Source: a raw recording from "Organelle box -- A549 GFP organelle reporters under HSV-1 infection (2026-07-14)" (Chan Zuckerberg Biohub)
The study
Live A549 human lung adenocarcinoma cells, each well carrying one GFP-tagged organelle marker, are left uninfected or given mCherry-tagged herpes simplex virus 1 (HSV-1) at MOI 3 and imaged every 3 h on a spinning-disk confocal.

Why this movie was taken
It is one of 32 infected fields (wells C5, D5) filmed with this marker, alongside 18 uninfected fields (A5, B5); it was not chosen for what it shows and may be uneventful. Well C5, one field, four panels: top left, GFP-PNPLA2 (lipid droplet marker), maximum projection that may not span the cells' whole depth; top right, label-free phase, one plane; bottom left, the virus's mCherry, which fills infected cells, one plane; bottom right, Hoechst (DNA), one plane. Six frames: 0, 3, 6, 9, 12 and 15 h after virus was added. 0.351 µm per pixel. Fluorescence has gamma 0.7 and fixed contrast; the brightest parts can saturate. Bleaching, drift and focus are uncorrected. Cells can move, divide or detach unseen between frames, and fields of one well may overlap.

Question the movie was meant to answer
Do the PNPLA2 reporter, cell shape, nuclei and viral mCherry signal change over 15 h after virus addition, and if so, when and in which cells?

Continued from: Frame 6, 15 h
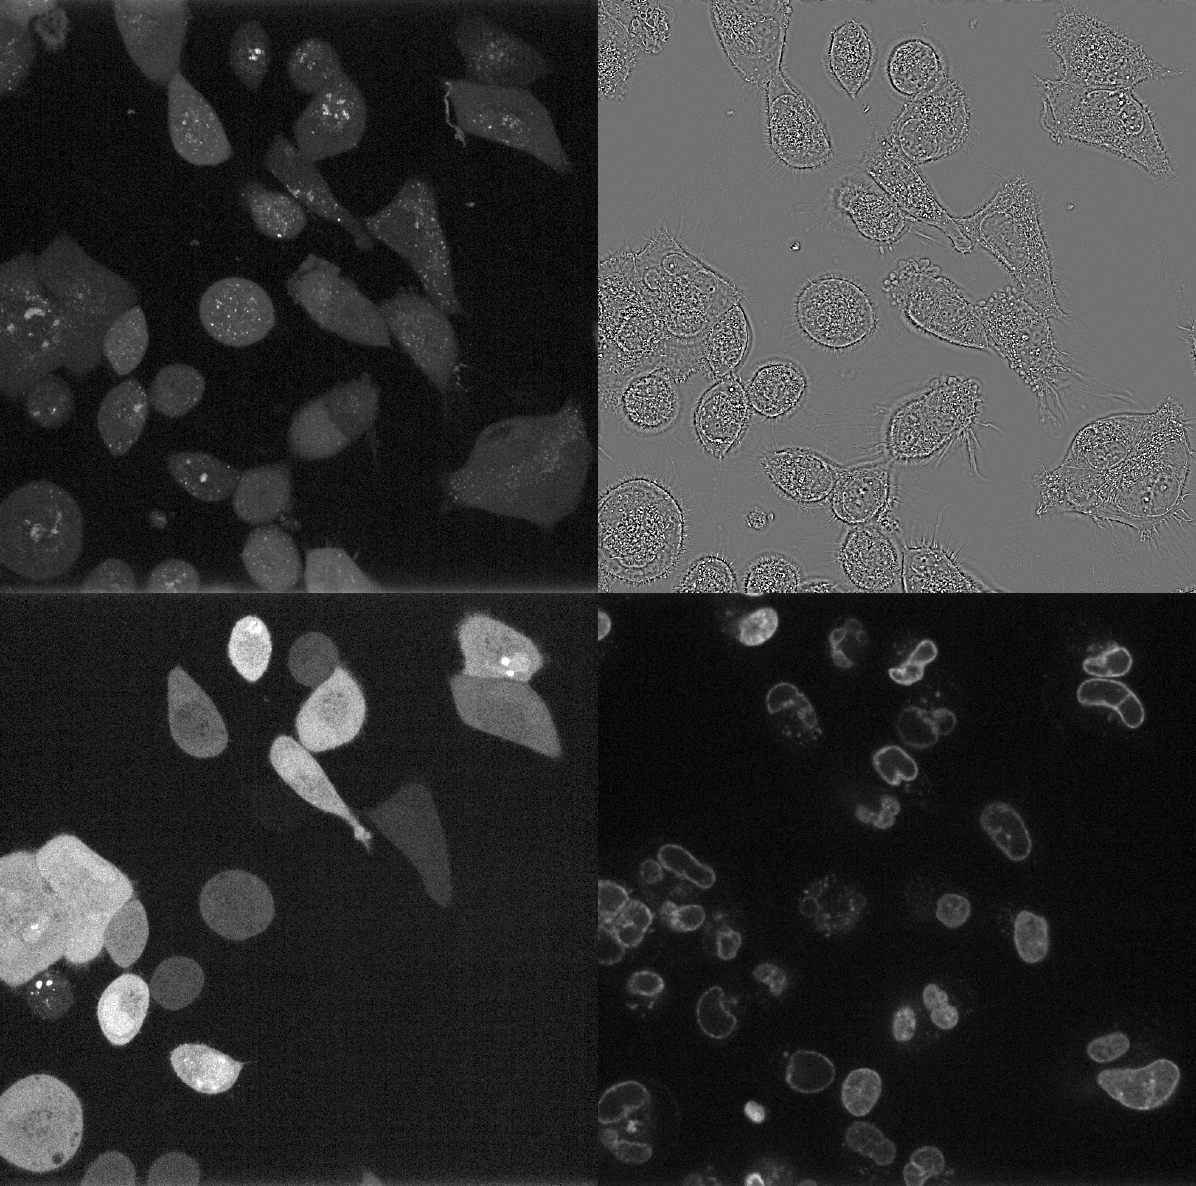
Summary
A549 cells keep neutral lipid in droplets, where PNPLA2 starts its breakdown, while HSV-1 turns the nucleus into a replication site and loosens the cell's attachments. At 0 and 3 h the cells formed a patchy, spread sheet, and one metaphase cell divided; mCherry was absent except for a trace in one cell at 3 h. Viral reporter was clear at 6 h in a few cells, spread by 9 h, and kept reaching new cells through 15 h, when the earliest expressers approached a plateau. Hoechst moved to the nuclear rim around reporter onset, usually within the same 3 h interval and in one cell clearly before it, as expected if replication compartments push chromatin outward. The sheet began opening by 6 h, when few cells had reporter, and broke into islands by 9 h; covered area fell from about two-thirds of the field at 3 h to about a third at 15 h. From 9 h in the first positive cell, and more widely from 12 h, PNPLA2 gathered into fewer, larger clumps in several strong expressers, while later or weaker ones mostly kept scattered puncta. At 15 h about a third of cells remained mCherry-negative with filled nuclei. Lysis was not caught, though one condensed remnant suggests a death.

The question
Largely yes. mCherry rises clearly from 6 h, hollow or rim-stained nuclei appear at 6 h and become common from 9 h, cells retract from 6 h with little further loss of area after 12 h, and PNPLA2 clumps mainly at 12 and 15 h. Two uninfected fields from other wells help with cause: their sheets fill in rather than retract, and hollow nuclei were not detected through 15 h, whereas two more infected fields, one from another well, repeat both changes. Retraction and nuclear change are therefore tied to infected wells, although retraction in single cells does not follow the reporter closely and some cells were abnormal at 0 h. PNPLA2 is weakest. The puncta loss by 3 h also occurs without virus, but from 3 to 15 h bright puncta fall about 75% here and about 60% in two other infected fields, against under 10% in the uninfected ones. Retraction, rounding, merging and projection depth could contribute, so this is not a measure of lipid; other work found more droplets in HSV-1-infected astrocytes (PMC8280141). Few wells and 3 h sampling limit cause and timing.

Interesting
1. Retraction runs ahead of reporter: the sheet loses area between 3 and 6 h while most cells have no detectable mCherry. Early viral proteins may act before the reporter shows, or signals and lost tension may pass between cells. Fairly sure of the order, unsure of the cause. Test by imaging every 20 min with an early viral marker such as ICP4, and with inactivated virus. The order of chromatin change and reporter, clear in only one cell, would be resolved by the same sampling with an ICP8 marker.

2. PNPLA2 forms thread-like networks in the large positive patch at 9 h and mostly clumps there by 12 h. The lipase may pass onto ER or other membranes, or droplets may line up before gathering. The pattern is clear, but its meaning and link to virus are uncertain. Test with a neutral-lipid dye plus ER and microtubule markers in infected and uninfected cells.

3. The triangular cell is among the first with a trace of reporter at 6 h, yet it brightens slowly and at 15 h is several times dimmer than most cells that started with it, keeping its spread shape and scattered puncta. Its infection may be slow or restricted, though weak reporter output is possible. Low confidence from one cell. Test by longer tracking, then staining that cell for ICP4 and a late viral protein.

